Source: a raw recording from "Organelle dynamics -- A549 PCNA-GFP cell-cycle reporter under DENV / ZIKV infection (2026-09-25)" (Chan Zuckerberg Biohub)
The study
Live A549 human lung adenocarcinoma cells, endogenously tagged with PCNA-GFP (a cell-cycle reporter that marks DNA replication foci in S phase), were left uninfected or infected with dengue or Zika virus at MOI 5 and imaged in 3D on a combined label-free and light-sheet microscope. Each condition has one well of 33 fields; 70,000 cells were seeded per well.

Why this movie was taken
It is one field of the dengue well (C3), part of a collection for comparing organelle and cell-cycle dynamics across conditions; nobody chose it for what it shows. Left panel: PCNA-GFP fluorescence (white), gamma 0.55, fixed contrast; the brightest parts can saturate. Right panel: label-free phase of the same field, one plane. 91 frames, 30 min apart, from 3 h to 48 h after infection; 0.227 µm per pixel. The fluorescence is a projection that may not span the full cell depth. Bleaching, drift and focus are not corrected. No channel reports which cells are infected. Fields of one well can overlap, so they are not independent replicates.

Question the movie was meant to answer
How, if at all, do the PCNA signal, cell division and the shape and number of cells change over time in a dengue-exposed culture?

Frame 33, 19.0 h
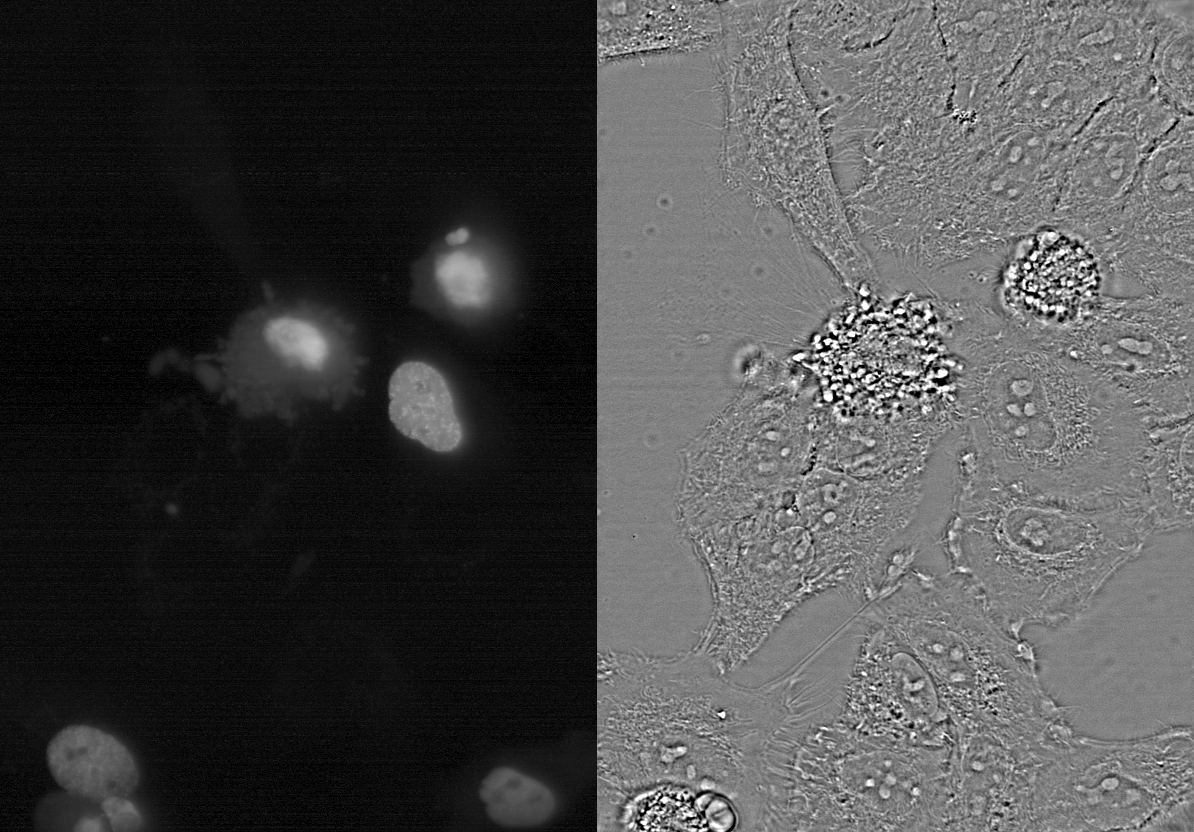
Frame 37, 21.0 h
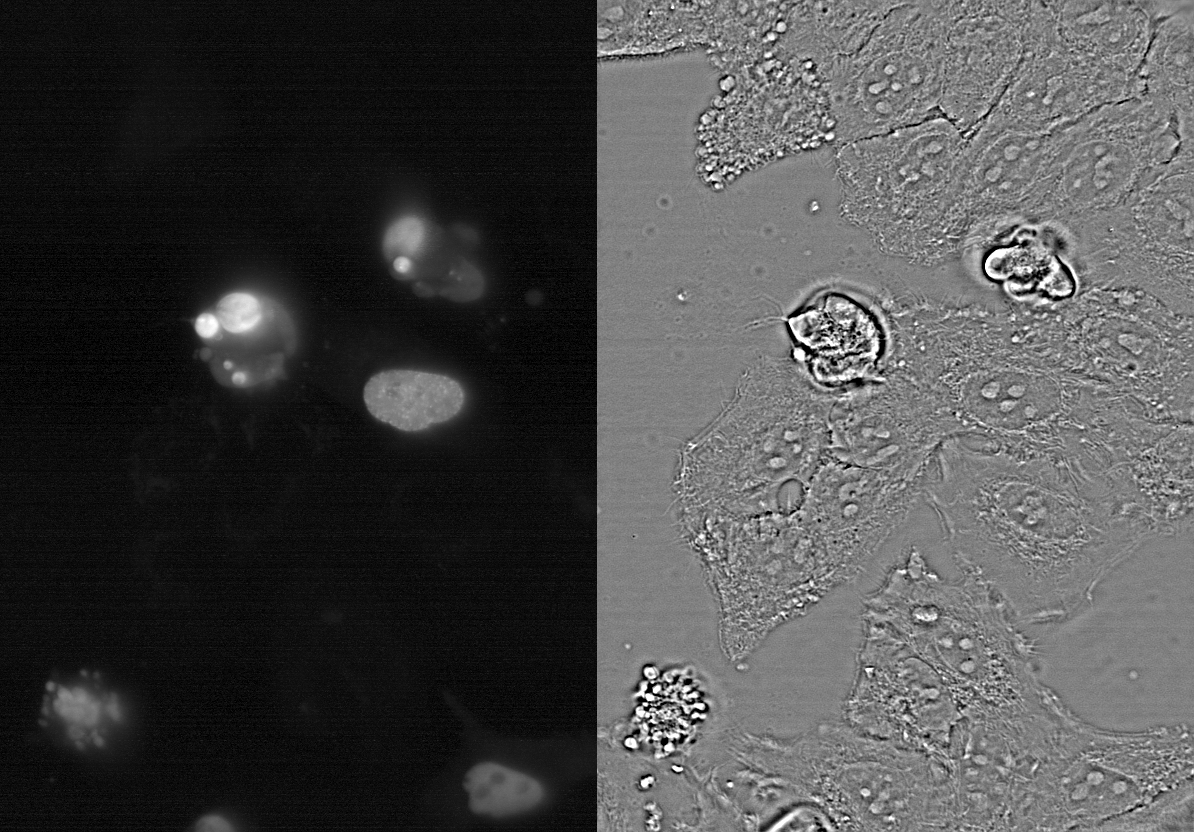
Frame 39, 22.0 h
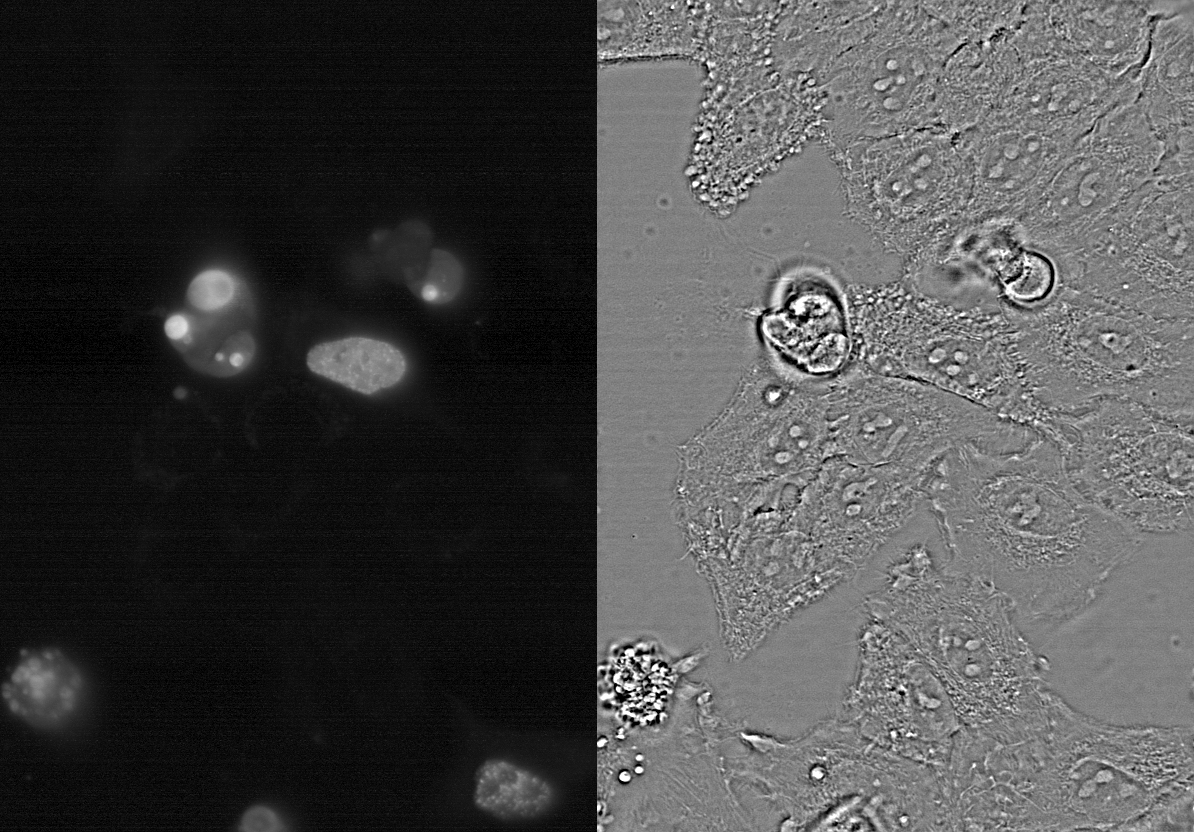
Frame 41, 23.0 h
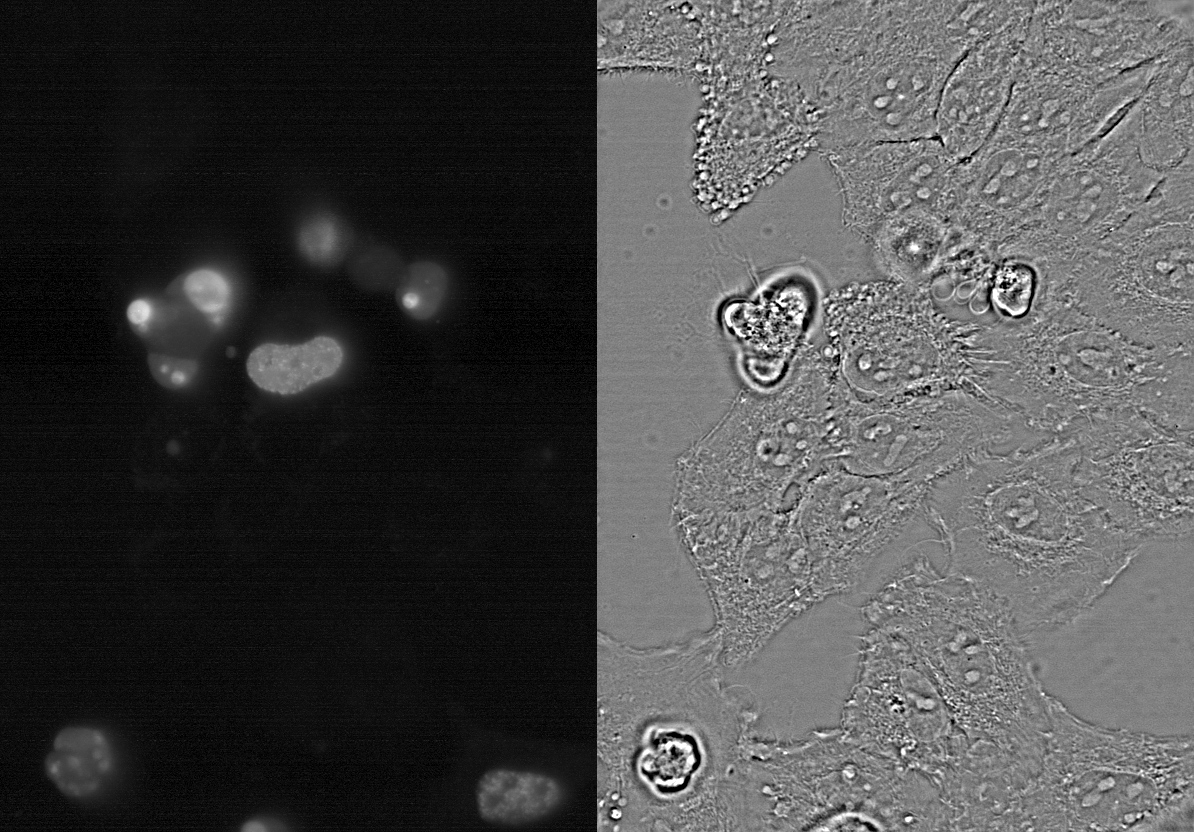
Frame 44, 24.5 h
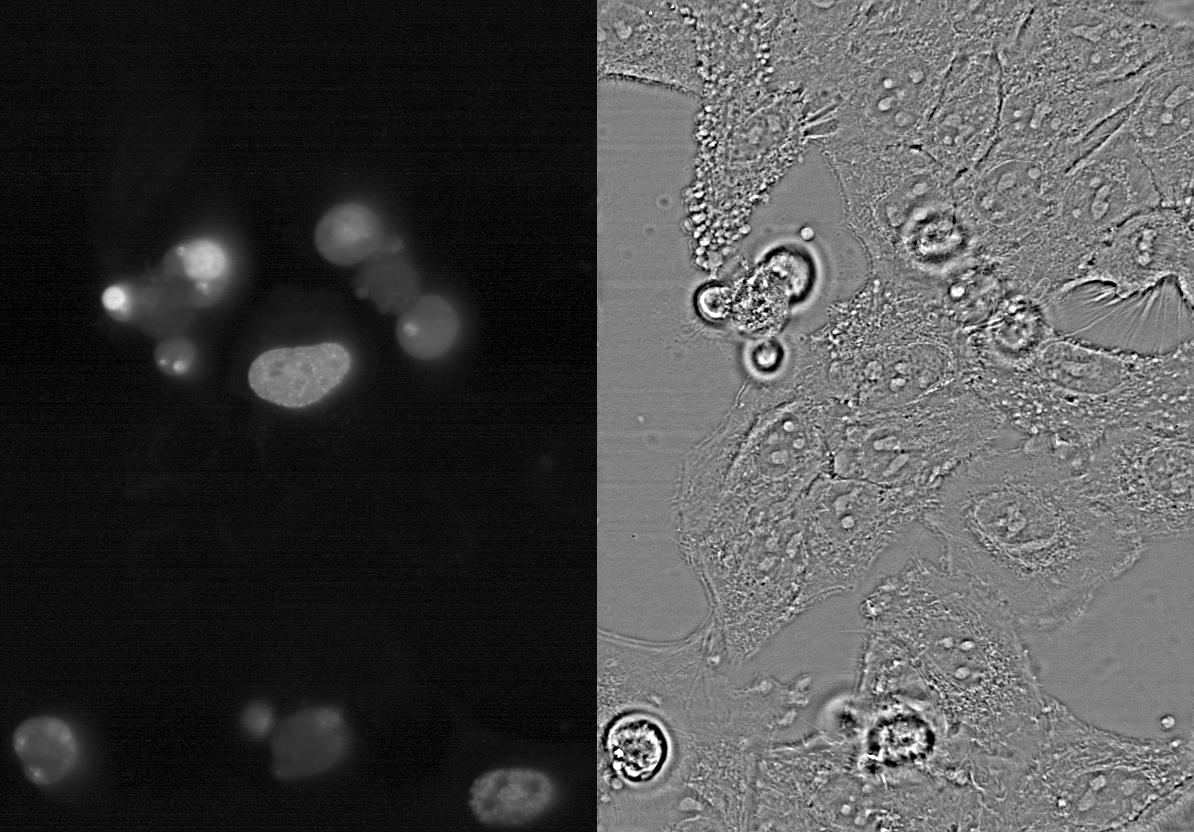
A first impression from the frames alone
Death falls first, and completely, on the PCNA-bright cells while low-PCNA neighbours keep dividing. Seen: every PCNA-bright cell followed dies (four at about 18-20 h, one at 31 h, one at 38 h) with a shrunken PCNA-retaining nucleus and blebbing. Low-PCNA cells cover most of the substrate, keep dividing to 48 h, and show no clear death before 38.5 h. Notes on uninfected fields say equally bright cells survived there, so the tag and light alone do not explain it. Inference: the PCNA-bright cells may be a clone more permissive to dengue, or the virus may lower tolerance to tag or light stress. A well effect is possible, because there is one well per condition, no infection marker, and few bright cells in this field.

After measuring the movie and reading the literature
In dengue fields, PCNA-glowing cells often die earlier
In one dengue-exposed field all six glowing PCNA-tagged cells died between 18 and 38 hours while most unlabelled neighbours lived on; the same order appeared in a second dengue field but not clearly in a third, where some glowing cells lasted to 48 hours.

What was not tested comes first: no channel shows infection, each condition has one well, scoring was not blind, and dim cells at risk were not counted outside the main field. Cause is therefore inferred.

The culture holds a minority of cells with strong nuclear PCNA-GFP and a majority with no visible nuclear peak. One mitotic dim cell is at background (11.3 against 11.4 grey), bright nuclei are at 114-128, but another dim mitotic cell and a dim nucleus reach 18-19, above empty samples. Since dividing cells need PCNA, the dim cells are probably untagged or silenced; a very weak tag is not excluded.

In the main field 6 of 6 bright cells die: four at 18-20 h, one near 31-32 h, one at 38 h; the detector times five. Most of about 20 dim cells survive and divide, though one at the top edge looks dead by about 36 h, earlier than first claimed. In dengue field 0211, 6 of 6 bright cells die, beginning at 19.5 h, and dim deaths begin at about 31.5-33 h. Dengue field 0384 goes partly against the claim: a dim cell dies first, at about 16 h; five bright deaths (22-37 h) overlap in time with dim deaths; three bright cells remain spread and one is newly rounded at 48 h. Over three fields 17 of 20 scorable bright cells die. None of 5 starting bright cells or their seen descendants dies in two uninfected fields. Zika is intermediate: four bright dead-cell tracks from 27.5 to 39 h, weakly examined.

Projection and excerpting: the fluorescence projection may miss depth and its black point may hide a weak tag, so 'no tag' is uncertain; it cannot create blebbing seen in phase. Phase is one plane, so floating or overlying dead cells may be missed or blurred. Cells crossing field edges, and possible overlap between fields, make the counts approximate and not independent.

The likeliest reading is a tagged sublineage that tends to die earlier after dengue exposure. A well or family effect is the main rival; tag or light stress acting together with virus is the next. Uninfected survival speaks against tag and light alone.

The nearest paper opened, PMC3817122, shows that host-cell state shifts dengue death in A549; subclone differences in A549 are reported for another virus (PMC5086603, opening only). What is left as new is a caution: in two of three dengue fields, the cells made visible by the reporter did not share the fate of most of the culture.

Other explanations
1. Well effect, or chance from few related families (about 25%). For: one well per condition; possible field overlap; sisters died 30 min apart; 0384 is mixed. Against: same order in main and 0211; no bright death seen in two uninfected fields.
2. Tag or light stress made lethal only with virus (about 15%). For: only the positive cells carry strong GFP. Against: bright cells divide under the same imaging without virus, and three in 0384 reach 48 h. The combination is untested: no dark control.
3. Cell-cycle vulnerability (about 5%). Against: dim cells also divide; of two sisters in main, one with foci and one without evident foci died 30 min apart.
4. Visibility bias, dim deaths being missed (about 5% as the whole explanation). For: the first reader missed the top-edge one, and scoring here was not blind. Against: dim deaths are plain in phase and detectable.

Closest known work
Nearest opened: PMC3817122 (passages read). Same: A549, dengue at MOI 5, 48 h, and host-cell state shifts death (sub-G1 16.2% with virus, 46.5% with virus plus IFIT3 knockdown). Differs: deliberate knockdown, population endpoints, no tagged-against-untagged comparison. Left as new: only the timing difference between reporter-positive and reporter-negative cells in one culture, in two of three fields. Not opened (search openings only): PMC5086603, A549 subclones differ in hepatitis E virus replication, not death; PMC9640912, live single-cell dengue reporter, no such comparison in the opening; PMC8718804, blue light alters motility of PC3 cells, no virus.

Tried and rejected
A first detector flagged healthy cytoplasm over much of the field and was dropped. The calibrated one still errs: in uninfected 0011 twelve dim tracks beginning after 20 h look like live vacuolated cells in a check, so dim tracks are not used as rates; bright debris that drifted is re-detected and was discounted; in 0384 the 23.5 h bright track is discounted because the cell there still looks alive at 25.5 h. The automatic live-nucleus count also errs: it gives 1 at 42 and 48 h in 0211 where I see no live bright cell, and 1 at 48 h in uninfected 0274 where several touching bright nuclei are visible. The persistent dim object in 0274 was there at 3 h. The picture limit left Zika to one contact sheet and the detector and prevented zooms of edge deaths.

